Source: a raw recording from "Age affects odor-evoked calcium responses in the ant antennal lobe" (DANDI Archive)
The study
The authors use volumetric two-photon calcium imaging in living clonal raider ants (Ooceraea biroi) to ask whether odour coding in the antennal lobe differs between young, nurse-like ants (about two weeks old) and older, forager-like ants (about two months old). Ants received five general odorants or two alarm pheromones, at 3% or 48% in paraffin oil, or the solvent alone.

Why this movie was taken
It is one of many recordings in that comparison, not chosen for what it shows. A 16-day-old worker received 48% ethylpyrazine, a general odorant, triggered from 2.4 to 7.4 s. GCaMP6s (brighter when calcium rises) is in Orco-positive olfactory sensory neurons, whose axons end in the glomeruli. Right antennal lobe; up is lateral, right anterior, though the picture may be rotated or mirrored. Top row: mean of 4 planes 25-70 µm deep; bottom: 4 planes 85-130 µm deep; other glomeruli are missed. Left: fluorescence, contrast fixed separately for each row. Right: dF/F against the first 3 volumes (dark grey no change, brighter a rise, black a fall). 40 volumes, 1.21 s apart, 0-47.18 s; 0.385 µm per pixel. Aligned only in x and y: depth shifts can cause flicker or mottling, and bleaching slow dimming.

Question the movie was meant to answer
Does fluorescence in the antennal lobe change around the ethylpyrazine stimulus, and if so where, when and for how long?

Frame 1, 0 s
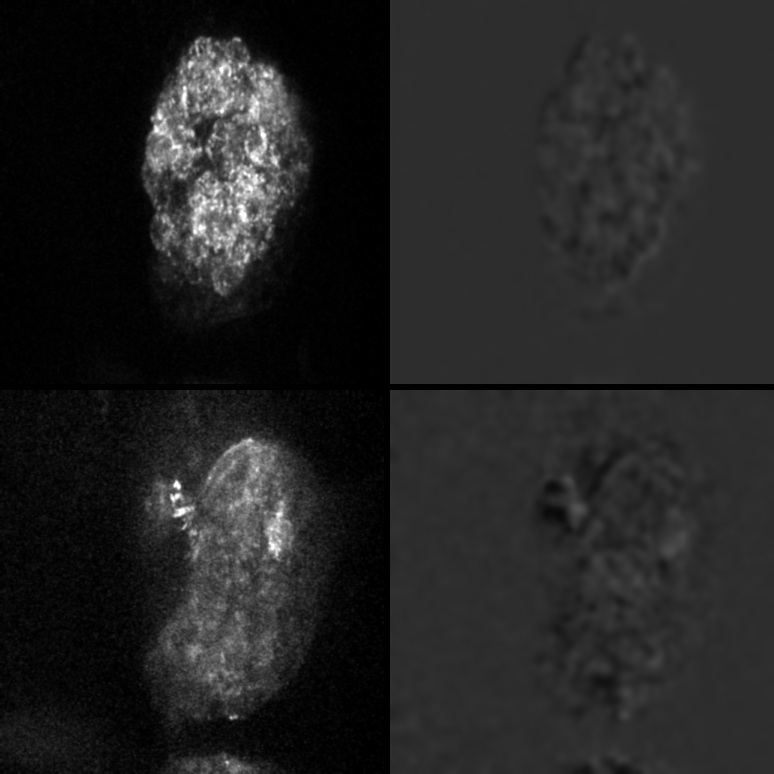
The antennal lobe is the ant's first odour-processing centre. Olfactory sensory neurons in the antenna each rely on an odorant receptor paired with the co-receptor Orco. When an odorant opens this channel, the cell depolarises and fires, and calcium enters its axon terminals. Axons sharing a receptor generally converge on one glomerulus, where they drive projection neurons and local interneurons. An odour is therefore represented by which glomeruli respond; clonal raider ants have about 500. Because GCaMP6s is in the sensory neurons, it reports this input rather than the lobe's output. The experiment asks which terminals in a young, nurse-age worker respond to concentrated ethylpyrazine, and for how long.

The lobe is now at rest, before odour. In the shallower planes, resting GCaMP6s outlines tightly packed, rounded glomeruli filled with speckled axon terminals. The deeper neuropil looks more diffuse, with a compact bright patch near its nominally anterior margin and bright spots just outside the opposite edge, possibly axon bundles or autofluorescent tissue. No glomerulus stands out as active in dF/F, though this volume helps define the baseline, so values near zero are expected. The paired light and dark marks at those bright spots fit slight tissue movement better than calcium signalling.

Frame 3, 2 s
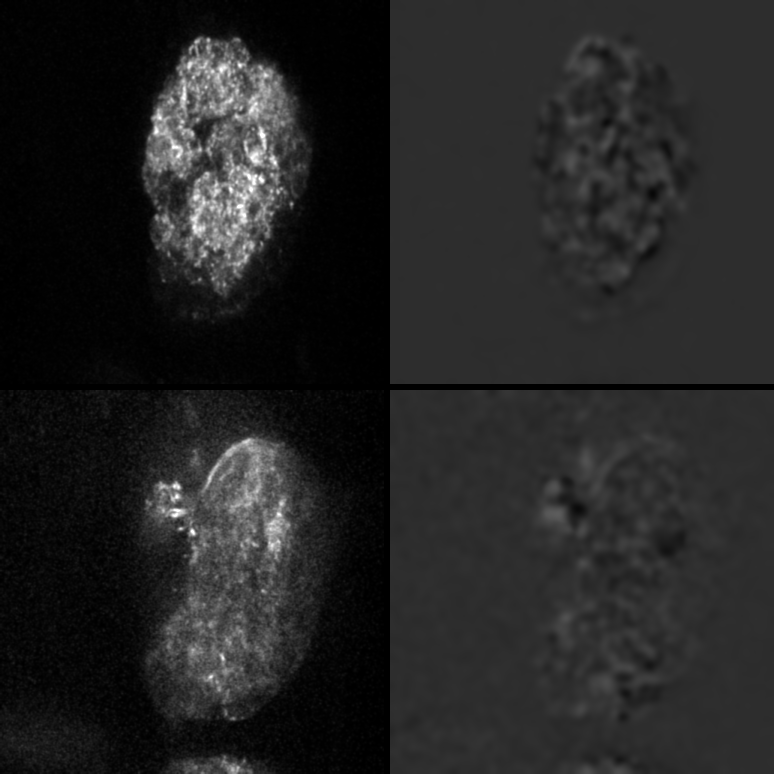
The sensory terminals still show no odour response. This volume is taken just as the ethylpyrazine valve is triggered, and odour probably still has to travel to the antenna, enter the sensilla and open receptor channels before calcium can build up in the axon endings. In neither depth range does a whole glomerulus brighten; the shallow terminals show only fine, intermixed light and dark mottling that does not follow glomerular borders.

The tissue itself has probably shifted slightly in depth. The spots outside the deep neuropil rearrange, and their light and dark marks reverse, while the compact patch near the anterior margin goes from slightly above to slightly below baseline. Calcium falling in that patch's axons is possible, but simultaneous changes in the spots outside the lobe favour movement. Since this volume also helps set the baseline, opposite deviations at its two ends are expected, and later responses must exceed this mottling.

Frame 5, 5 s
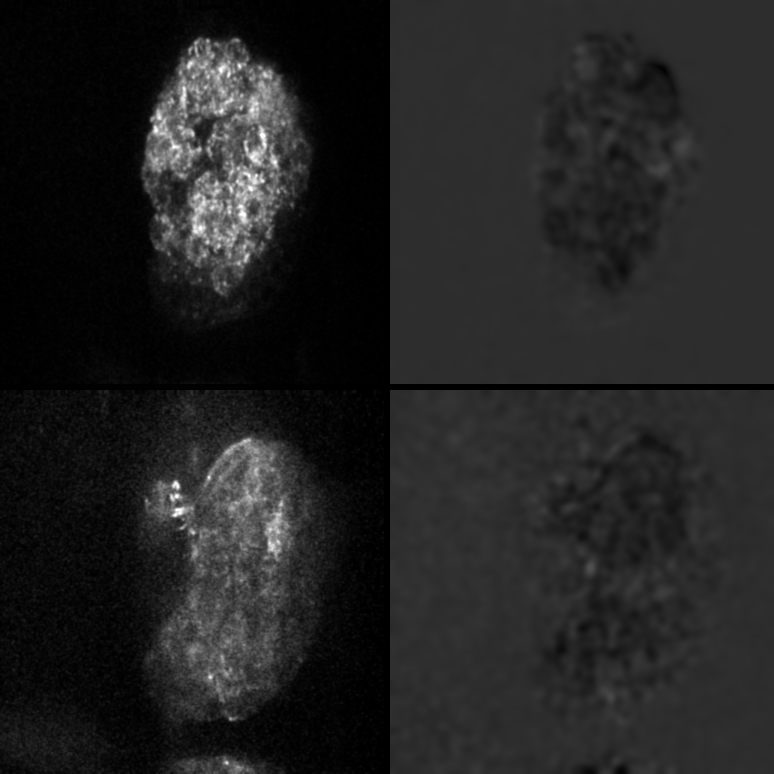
About halfway through the odour pulse, the sensory terminals show at most the first hint of a response. A small area at the anterior edge of the shallow neuropil stands about 5% above baseline while the surrounding lobe has fallen below it; calcium may be starting to enter these axon endings, but one volume cannot separate so small a rise from movement. No other glomerulus rises clearly at either depth. GCaMP6s normally reports strong firing within about a second, so the odour may be reaching the antenna late, or most axons tuned to ethylpyrazine may lie outside the sampled planes.

Elsewhere, much of the lobe falls slightly below baseline between 4 and 5 s, most distinctly in a rounded area at the lateral-anterior edge of the shallow neuropil. Odour could suppress spontaneous firing in some sensory neurons, or local interneurons could reduce calcium entry at their terminals. However, the speckled texture of the shallow terminals returns in the same step close to its arrangement at 0 s, and the spots outside the deep neuropil rearrange. A shift in depth therefore probably explains much of the change, perhaps with some bleaching. The rounded area would count as an inhibited glomerulus only if its dimming persists independently of these shifts.

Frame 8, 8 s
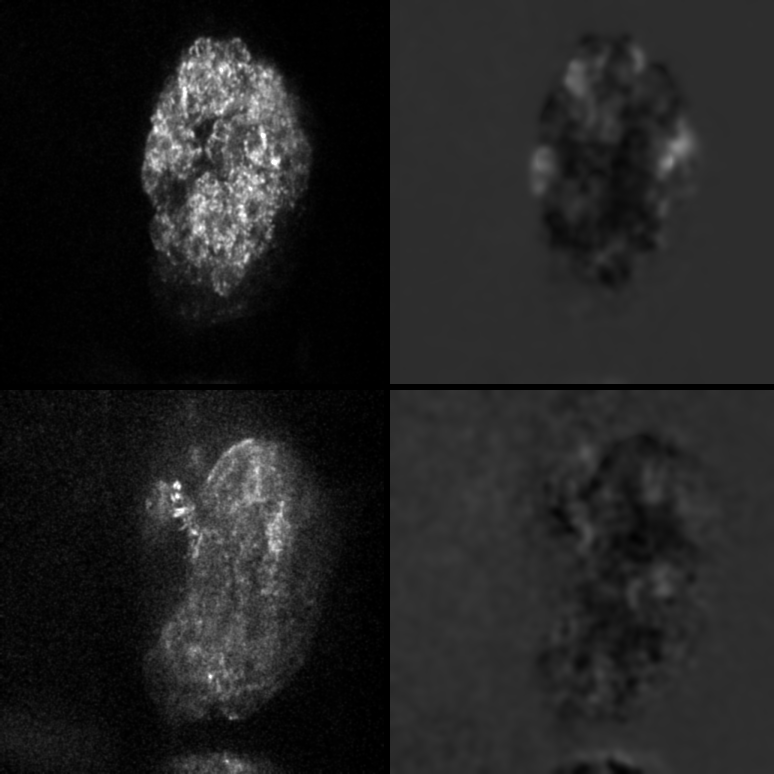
Ethylpyrazine has now activated a small, spatially separate subset of sensory axon terminals. In the shallower planes, a cluster at the anterior edge reaches about 17% above baseline by 6 s, from a faint start at 5 s, with a weaker rise at the posterior edge; both strengthen to about 30% and 17% by 8 s. Calcium probably enters these endings as receptor-driven spikes arrive. The same two clusters brighten on the same schedule in a second ethylpyrazine trial of this ant, and only weakly when it receives an alarm pheromone, so the odour explains them better than airflow does. Lateral patches also join by 7 s, but they are less secure: the one nearer the anterior edge brightens similarly with the alarm pheromone, and the other barely rises in the second ethylpyrazine trial.

A weaker patch in the deeper planes, just medial to the compact anterior patch, may be another glomerulus. The active terminals remain bright about 1 s after the valve closes, probably through lingering odour, continued firing and slow GCaMP6s decay.

Much of the remaining shallow lobe darkens further. Presynaptic inhibition or suppressed firing could contribute, but similar darkening accompanies the alarm pheromone, so depth shifts and bleaching are likelier than inhibition specific to ethylpyrazine. The rounded lateral-anterior dimming is no longer distinct, weakening the case for an inhibited glomerulus.

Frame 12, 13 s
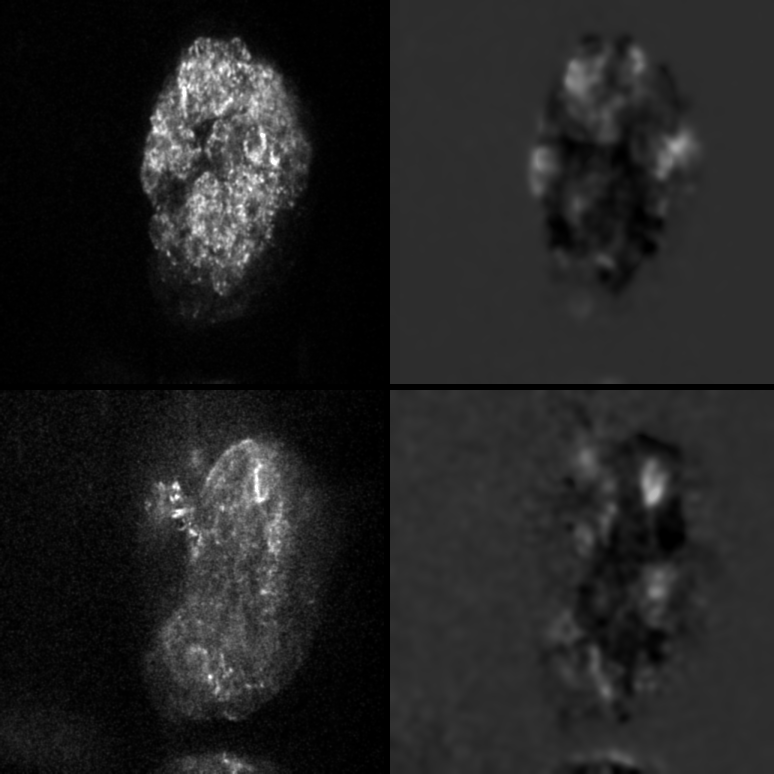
The first-activated sensory terminals stay elevated about 6 s after the valve closes. In the shallower planes, the anterior and posterior clusters are strongest near 11 s, at about 41% and 24%, and have lost little by 13 s, while the lateral patches strengthen until about 11 s and then hold. GCaMP6s usually decays within a few seconds of firing stopping, so lingering odour or continued receptor-driven firing probably sustains these signals. In fruit flies, some odorants keep their receptor neurons firing long after a brief pulse, and certain pyrazines appear to act similarly (PMC4735300).

The strongest deep signal, near the lateral end, rises from about 5% to 32% between 8 and 10 s, 3–4 s after the shallow clusters, and reaches nearly 50% by 13 s. It is probably a late-responding axon bundle or glomerulus. The compact anterior patch and the spots outside the lobe hardly change in the step when the streak appears, and the corresponding structure brightens at the same moment in this ant's second ethylpyrazine trial but not with an alarm pheromone. The compact patch then dims progressively, as it also does with the alarm pheromone, which fits drift or bleaching better than inhibition by this odour. The weaker patch medial to it, first seen by 8 s, strengthens in place and may be another deep response.

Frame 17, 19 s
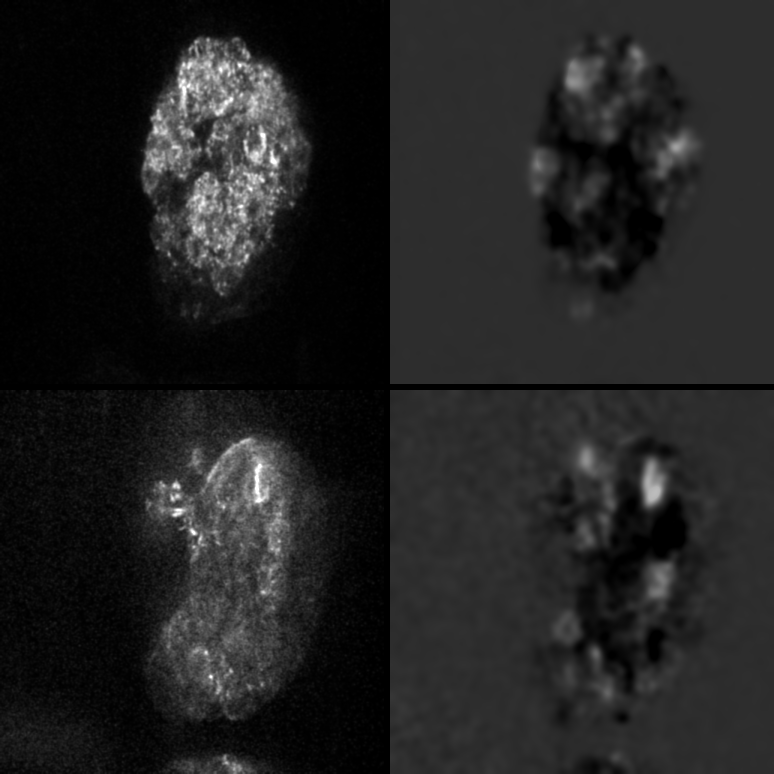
The ethylpyrazine-activated sensory terminals are beginning to recover, but only slowly. About 12 s after the valve closes, the shallow anterior and posterior clusters have fallen from about 35% and 22% at 13 s to about 29% and 17%, while the lateral patches hold almost unchanged. So slow a fall outlasts the usual GCaMP6s decay, so odour retained in the sensilla or persistent receptor firing probably still drives calcium entry. Bleaching or drift could account for part of the decline, because surrounding glomeruli darken over the same interval.

In the deeper planes, the lateral streak gains a little and holds near 57%, so these probably odour-driven axons have not begun to recover. The patch medial to the compact anterior patch stays bright and strengthens in place, while the loss over the compact patch deepens and spreads gradually. Lasting inhibition could contribute, but continuing depth drift fits this gradual, opposed pattern better. A small ring at the posterior margin, faintly present since about 11 s, sharpens; it could be terminals around a glomerular rim or a border drifting into view, and its slow growth makes it weak evidence for an odour response.

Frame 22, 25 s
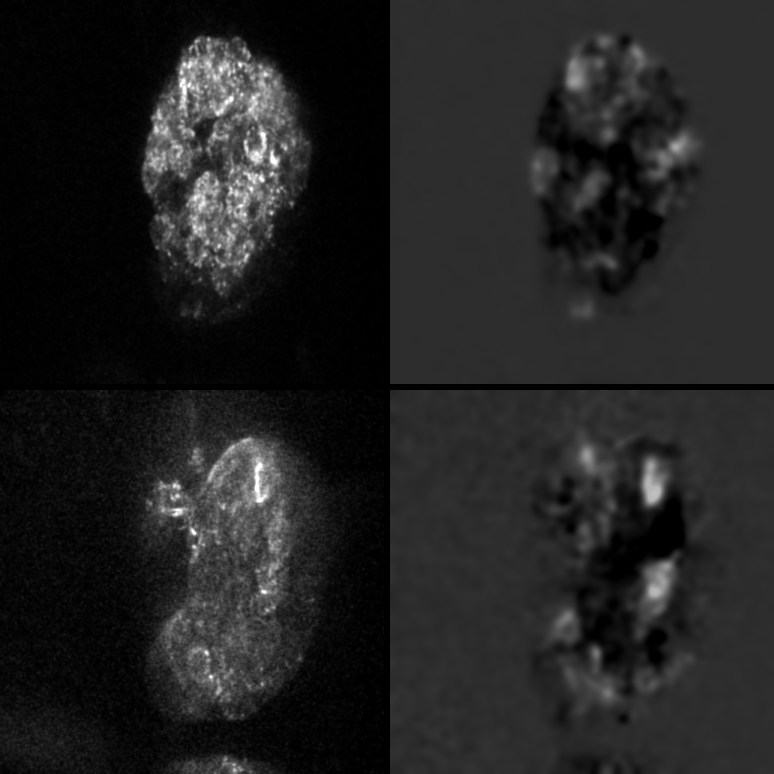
The shallow ethylpyrazine-activated terminals recover very little over this interval. Almost 18 s after the valve closes, the posterior cluster has weakened slightly, from about 17% to 13%, while the anterior cluster stays near 29% and the lateral patches near their levels at 19 s. Retained odour or persistent receptor firing could still be sustaining calcium entry, although drift could contribute. The deep lateral streak also holds near 60%.

Other deep structures keep changing. The patch medial to the compact anterior patch brightens from about 28% to 47% and lengthens medially, the posterior ring strengthens, and a faint rise spreads along the medial margin, while loss over the compact patch extends inward. Late recruitment of sensory axons is possible, but a gradual change spanning gains and losses, without a new stimulus, more probably reflects tissue moving through the sampled planes. The speckled strand along the anterior side also changes form in resting fluorescence, as loops of terminals come into view there. The medial patch's early rise may therefore include calcium, but its continued growth probably owes much to drift.

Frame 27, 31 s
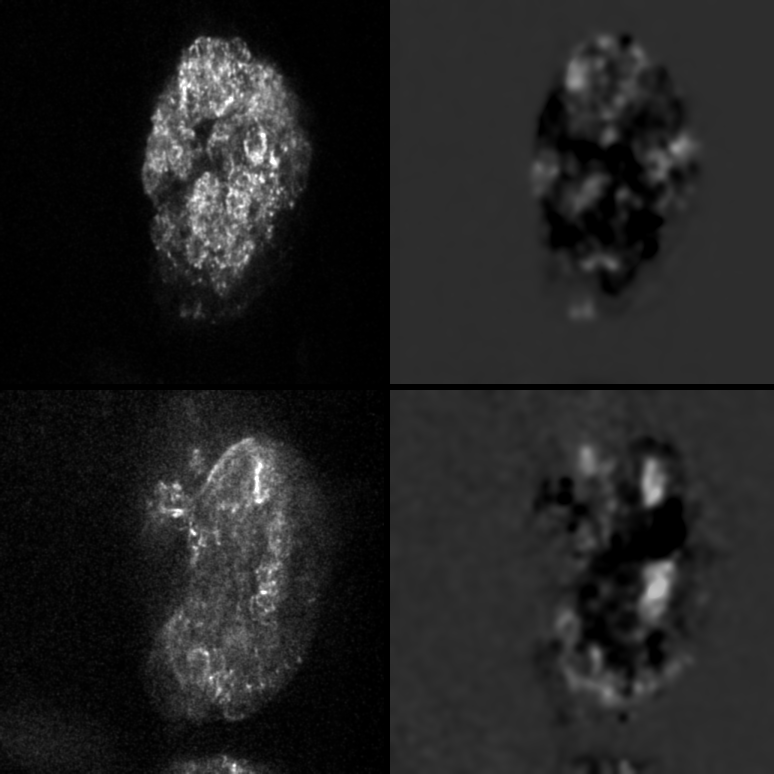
The ethylpyrazine-activated sensory terminals recover further, but unevenly. About 24 s after the valve closes, the shallow anterior cluster has slipped from about 29% to 24% since 25 s, and the patch at the anterior-lateral edge from about 29% to 19%. The posterior cluster is nearly level at 11%, and the main lateral patch holds near 33%. Falling calcium as odour clears from the sensilla could explain the fading clusters, and some axons may still be firing. A patch that hardly decays is less expected of lingering odour alone, so a slow shift of tissue relative to the first volumes probably contributes there. The early rise is good evidence for an odour response, while its true duration remains uncertain.

The deeper planes show no convincing new recruitment. The lateral streak dips a little, from about 60% to 52%, and the patch medial to the compact anterior patch strengthens slightly. The posterior ring weakens and becomes hollower. The loss extending inward from the compact patch stays about as wide, and the spots outside the neuropil darken further; since they lie outside the glomeruli, this again favours drift over spreading inhibition.

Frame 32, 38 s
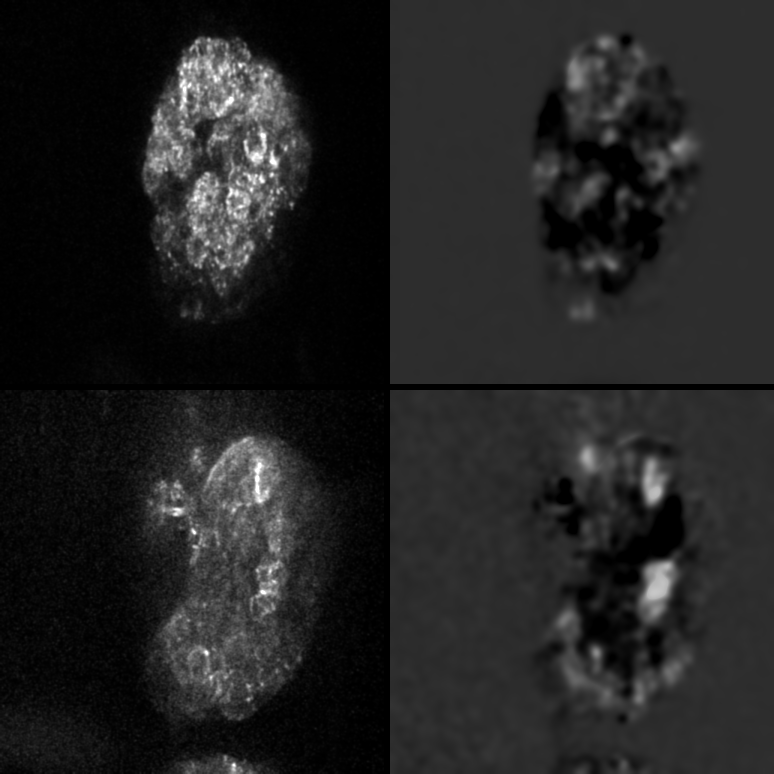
The sensory terminals show no new response, and recovery of the shallow ethylpyrazine-activated clusters pauses. About 30 s after the valve closes, the anterior cluster remains near 23%, the posterior near 10% and the main lateral patch near 35%, with no fall beyond the flicker since 31 s. Slowly released odour or a tonic receptor response could hold firing steady over so short a span, as some receptor neurons do for minutes in fruit flies (PMC4735300); a lasting tissue shift could also contribute. The pause alone does not distinguish them.

The deep planes again change by small, opposed steps. The patch medial to the compact anterior patch brightens slightly, while the loss extending inward from the compact patch narrows at about 35–36 s and widens again by 38 s, which argues against steadily spreading inhibition. A thin arc along the lateral margin becomes distinct at 38 s, and a central shallow glomerulus shows a clearer rim in resting fluorescence. Both fit tissue borders moving through the sampled planes better than late recruitment of axons.

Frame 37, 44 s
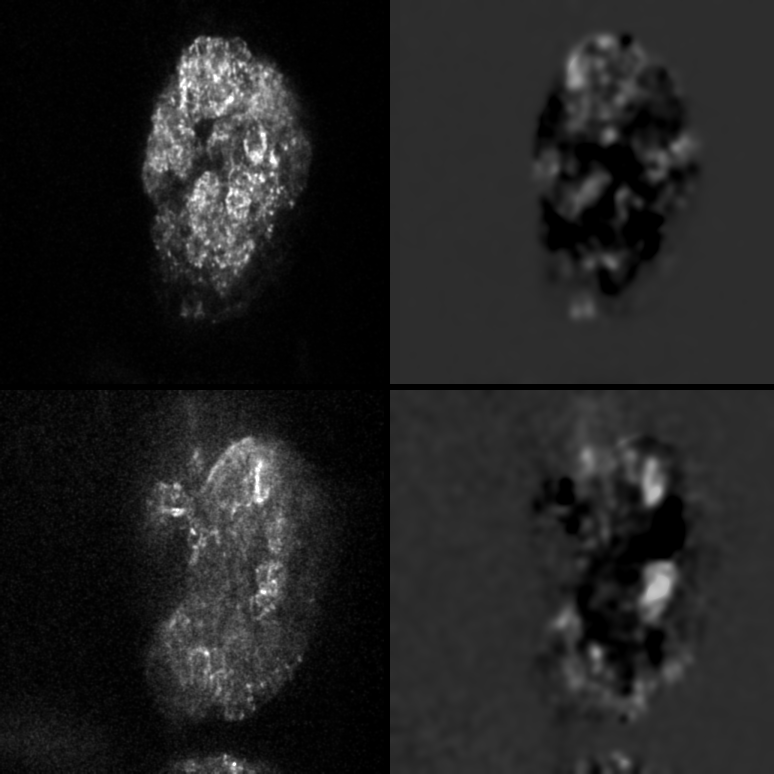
The ethylpyrazine-activated sensory terminals resume their slow recovery, with no new calcium response in either depth range about 36 s after the valve closes. The shallow anterior cluster falls from about 23% at 38 s to 15%, and the posterior from about 10% to 6%, so calcium in these endings is probably still returning toward rest; drift could add to the fall. In this ant's second ethylpyrazine trial the same clusters also fade over tens of seconds, as slowly clearing odour or tonic receptor firing would predict. The main lateral patch does not fade, which fits a lasting tissue shift better than firing sustained by odour.

The deep lateral streak and the patch medial to the compact anterior patch persist almost unchanged. Ring-like glomerular outlines near the posterior end remain clear in resting fluorescence, while the rise along the medial margin weakens slightly with some flicker, as expected if borders are slipping through the sampled planes; reduced calcium in those terminals is possible but less likely. The thin lateral arc seen at 38 s varies from volume to volume and is not a separate calcium event.

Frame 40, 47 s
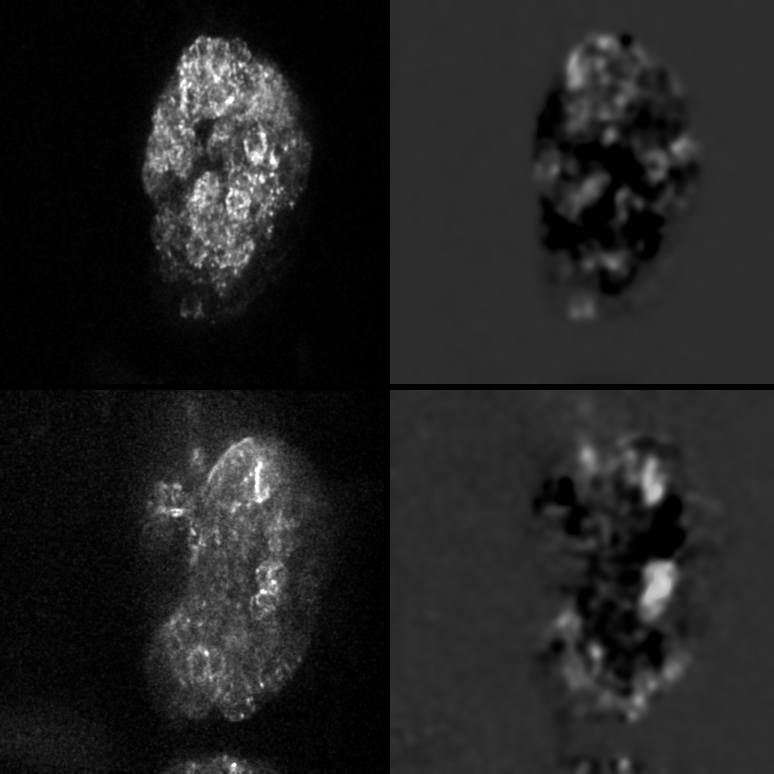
The sensory terminals end the recording without a new response and without fully returning to baseline, almost 40 s after the valve closes. The shallow anterior cluster lies near 18% and the posterior near 4%, while the main lateral patch still holds near 35%. In the deeper planes, the lateral streak and the patch medial to the compact anterior patch persist, while the loss extending inward becomes patchier. The posterior ring-like outlines remain visible in resting fluorescence.

Overall, the best evidence for ethylpyrazine input is the shallow anterior and posterior rise that emerges at 5–6 s, is strongest near 11 s and fades slowly, with a pause at 31–38 s. The deep lateral streak, rising between 8 and 10 s, is probably a second, later input: like the shallow clusters, it recurs on schedule in another ethylpyrazine trial of this ant. An alarm pheromone delivered at the same time raises those clusters only weakly and the streak not at all, making airflow an unlikely sole cause, although no solvent trial was compared. Lingering odour or tonic receptor firing probably prolonged the responses. Drift still obscures their true end, especially for the lateral patches and the streak, and leaves the medial deep patch and inhibition unproven.

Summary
Orco-positive sensory neurons convert odour into spikes, and calcium then enters their axon terminals in particular glomeruli, where GCaMP6s reports it. Through about 4 s, the terminals showed only mottling. A faint anterior rise at 5 s became clear in the shallower planes by 6 s, joined by a weaker posterior rise. These reached about 41% and 24% near 11 s, and lateral patches brightened over the same period. In the deeper planes, a lateral streak rose sharply between 8 and 10 s and then stayed high. The anterior and posterior clusters and the streak recur on schedule in this ant's second ethylpyrazine trial; with an alarm pheromone the clusters rise only weakly and the streak not at all. Ethylpyrazine therefore probably activated a spatially restricted set of inputs at both depths. The shallow clusters faded slowly, pausing at 31–38 s, to about 18% and 4% at 47 s. Lingering odour or tonic receptor firing could explain this slow recovery. Much of the surrounding lobe, the compact deep patch and spots outside the neuropil darkened, while a patch medial to the compact patch grew until late. These gradual, opposed changes fit depth drift and bleaching better than suppression and late recruitment of axons.

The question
Yes for onset and place; only partly for duration. Fluorescence changes around the stimulus, most convincingly in anterior and posterior clusters of the shallower planes: faint at 5 s, clear by 6 s and strongest near 11 s. The deep lateral streak follows at 8–10 s. Lateral shallow patches also brighten, but are less specific: one brightens similarly with the alarm pheromone, and the other barely rises in the second ethylpyrazine trial. All these rises outlast the pulse. The anterior and posterior clusters decline over tens of seconds, but their true end is uncertain because drift accumulates, and the streak shows no recovery by 47 s. The medial deep patch is already faintly bright by 8 s and could include a response, but its growth to the end is not tied to the odour. The same-ant trials make airflow or movement an unlikely sole cause of the early rise, although no solvent trial was compared.

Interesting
1. The deep lateral streak begins 3–4 s after the shallow anterior cluster, here and in the second trial. Receptor types may differ in sensitivity or kinetics, giving odour coding a temporal component. Confidence is moderate for the delay, low for its cause, because movement could still distort the deep signal. Repeated trials at several concentrations, with a calcium-insensitive reference fluorophore, would test this.

2. Sensory terminals form ring-like outlines in some glomeruli: centrally in the shallower planes and posteriorly in the deeper ones, clear at 38 to 47 s. These axons may end mainly near the glomerular rim, as stained sensory axons do in honeybees (PMC4148592), leaving the core to other neurons. Confidence is moderate for the rings, low for their meaning. High-resolution stacks with projection-neuron and synaptic labels would test it.

3. The lobe's largest sudden shift comes between 1 and 2 s, just before or as the valve is triggered, and has largely reversed by 5 s; slow drift then continues to the end. A similar step occurs at the same moment in this ant's second ethylpyrazine trial and its alarm-pheromone trial. It may come from the valve, the start of scanning or a reflex of the ant, rather than from the odour. Confidence is low. Comparing solvent, odour and no-stimulus trials while filming the ant and measuring depth would test it.

